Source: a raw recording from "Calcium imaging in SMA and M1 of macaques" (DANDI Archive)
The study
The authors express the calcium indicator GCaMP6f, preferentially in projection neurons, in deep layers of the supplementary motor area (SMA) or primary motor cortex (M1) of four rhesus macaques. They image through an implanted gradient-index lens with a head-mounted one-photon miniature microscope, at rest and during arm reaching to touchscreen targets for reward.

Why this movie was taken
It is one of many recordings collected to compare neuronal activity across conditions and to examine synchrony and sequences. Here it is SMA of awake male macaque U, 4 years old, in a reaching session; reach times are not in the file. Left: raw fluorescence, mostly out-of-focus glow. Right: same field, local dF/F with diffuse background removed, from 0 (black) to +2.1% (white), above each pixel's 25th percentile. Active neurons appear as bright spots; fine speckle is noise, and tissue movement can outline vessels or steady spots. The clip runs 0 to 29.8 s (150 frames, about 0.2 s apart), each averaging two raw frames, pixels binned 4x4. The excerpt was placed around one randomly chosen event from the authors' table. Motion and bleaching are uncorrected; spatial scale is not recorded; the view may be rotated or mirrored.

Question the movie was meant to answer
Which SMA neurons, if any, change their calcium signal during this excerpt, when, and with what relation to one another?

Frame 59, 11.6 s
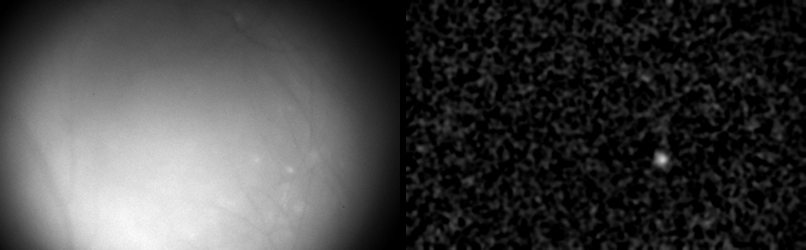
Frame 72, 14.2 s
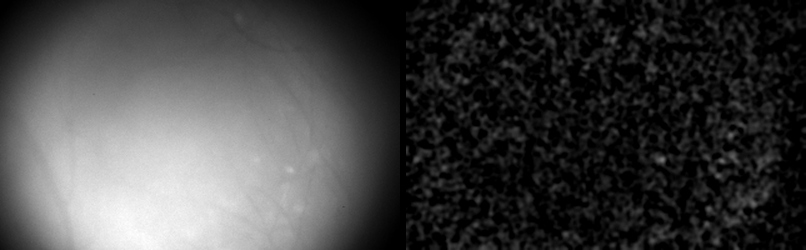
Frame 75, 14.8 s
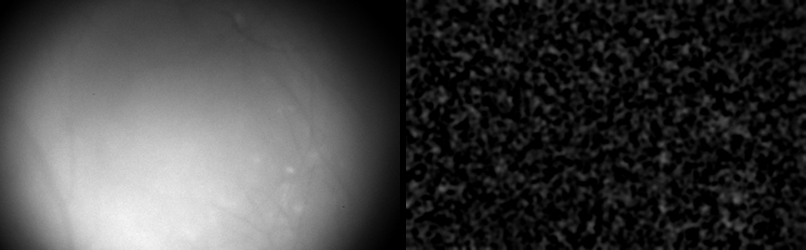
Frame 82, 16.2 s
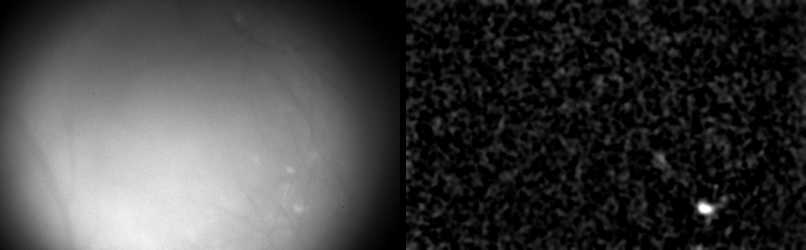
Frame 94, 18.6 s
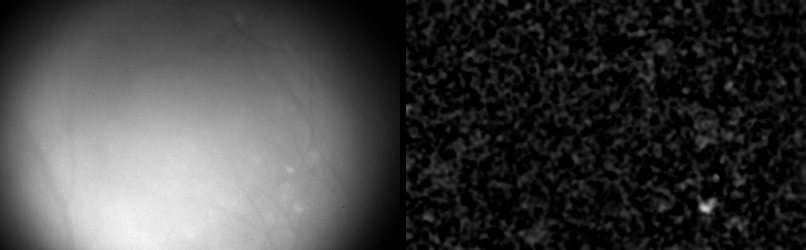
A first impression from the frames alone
A compact body moves slowly past a neuron as that neuron begins its strong burst. Seen: a bright body is present at 15.0 s, is a hook at 15.2 s beside the still-quiet soma, and has passed beyond it by about 16.0 s, when a separate blob lies past the soma. The soma's own GCaMP6f rise starts at 15.8 s. Established: red cells usually cross capillaries far faster than a few cell widths per second, while white cells can squeeze or crawl slowly. Inference: this may be a slowly passing white cell or a plasma gap behind a partial plug. The less likely but more novel reading is a calcium signal spreading along a process before somatic firing. The near coincidence in time makes the two readings worth separating. It happens once, so chance is possible.

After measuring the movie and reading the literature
A blood gap slides past a firing neuron
Once in one macaque recording, a small bright patch slides along a dark blood vessel beside a neuron, most likely a white blood cell or a gap in the red cells, and the neuron's flash about half a second later is best treated as coincidence because it was seen only once.

What could not be tested comes first. There is no dye or second colour, no full-rate session, and just one passage and one burst. The identity of the body is therefore inferred, and a link with firing is untested.

The movement itself is seen, once in one of six movies. A compact bright patch appears at 15.0 s beside a quiet soma in monkey U's SMA, moves little until 15.4 s, when it is stretched over 22 rows, then travels about 10-14 display pixels per frame down a dark vessel, reaching the lower edge at about 16.0 s. Against a corrected null with maximum 6.3 its peaks are 8.9, 8.4, 6.8 and 9.3 at f76-79; f80-81 are 6.3 and 5.8 against 5.1 below the soma. A streak filter gives 8.9 on this vessel and at most 5.6 on five parallel tracks.

Could processing have made it? It is in the raw panel, and local shift is at most 0.17 px, so the band-pass, baseline and tissue motion are unlikely sources. Averaging two raw frames may produce some of the 22-row stretch and blurs speed. Placing the excerpt around a calcium event favours clips with a burst in them, which makes the coincidence less surprising. The 30 s length prevents a rate estimate.

At rows 222 and 243 the patch is bright for one frame each, in order. That is translation. The one clear neurite in this movie instead stays lit for about seven frames, joined to its soma. These points favour a white cell or plasma gap that removes haemoglobin absorption, at about 0.80. Several measurements do not help: the absorption-ceiling test passes at only 2 of 6 frames; the first position fades over three frames; the patch starts 3.2 px off the vessel line; row 232 brightens again at f83; no upstream approach and no significant dark pile-up are seen.

The soma rises at 15.8 s, after the patch has moved beyond it. This is one pairing in one movie, picked afterwards. Only 2 of 30 bright spots burst strongly in the clip, too few to test.

No comparable passage was found in 5 of 5 other movies. Two filter candidates, below their movies' own control maxima, showed no moving body. The filter found 134 of 134 idealised injections, but vessel tracing was incomplete and missed this very vessel.

In the passages searched the paper mentions vessels only as rejected profiles. The nearest known result opened is PMC5871877, moving absorption gaps in nailfold capillaries; PMC10587353 shows white cells against red cells through a GRIN objective. What is left as new is only the setting. Its use is as a caution: a vessel patch beside a soma can look like a dendritic event.

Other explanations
Calcium spreading along a neurite of this soma before firing: about 0.08. For: starts beside the soma about 0.5 s before its rise, first position fades over three frames. Against: later positions light singly and in order, moving away. In the one clear comparator in this movie (soma active from 8.2 s), a box about 14 px out stays at z about 2.7-5.3 for seven frames, f42-48, attached to its soma. That is 1 comparator neurite, and the lit somata viewed in two other movies also stayed put.
Calcium wave in endothelium, pericyte or glia: about 0.03. For: on the vessel. Against: one-frame dwell, indicator mainly in neurons (paper).
Autofluorescent particle or cell in blood: about 0.06. Not excluded, since the absorption-ceiling test is mixed.
Tissue motion, focus change or processing: about 0.03. Against: local shift at most 0.17 px, no matching change on parallel tracks, visible in raw.
Passage and burst causally linked, either direction (a separate question from identity): below 0.05; untested.

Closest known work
PMC5871877 (opened in passages), the nearest: moving optical absorption gaps in human nailfold capillaries under 420 nm light, used as proxies for white cells; red cells gather upstream and are depleted downstream. Same: bright compact gap in a dark vessel. Differs: skin, no neurons or GCaMP.
PMC10587353 (opened in passages): white cells stand out against absorbing red cells through a miniature GRIN objective in human oral mucosa, rolling at 58 +/- 28 um/s, stop-and-go in inflamed tissue. Same: blood-cell contrast and irregular slow movement. Differs: 530 nm back-illumination, mucosa.
PMC13345946 (opened in passages): GCaMP miniscope with a model of absorption dimming the fluorescence. Differs: no single blood-cell passage in the passages read.
PMC7763965 (abstract opening only): white cells as visual gaps in nailfold. PMC8754422 (abstract opening only): capillary stalling.
Left as new: only the setting, one such passage in GCaMP glow in deep monkey cortex, if the identification is right.

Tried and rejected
Phase-correlation registration, possibly locked to fixed-pattern pixels; replaced by pixel repair and local Lucas-Kanade. First automatic vessel search did not find the event, so its negatives were dropped; a check scored the event vessel by hand trace as positive control, but the automatic traces still missed it. First z null excluded the soma rows; replaced. Faint second streak at about f94-100 on this vessel in the kymographs: no body visible in the difference frames, left unproven. Dark trailing zone: not above null. The free 2D tracker split this event into two 3-frame pieces and gives as many 3-frame tracks in shuffled frames in several movies, so its negatives are not relied on. Candidates in other movies viewed and rejected. Local-maximum count: 30 bright spots in the field, of which 2 had a rise above 6 noise units in 30 s (the 8 s soma and this one), so strong bursts are too few to test timing. No physical speed given: scale is unrecorded.

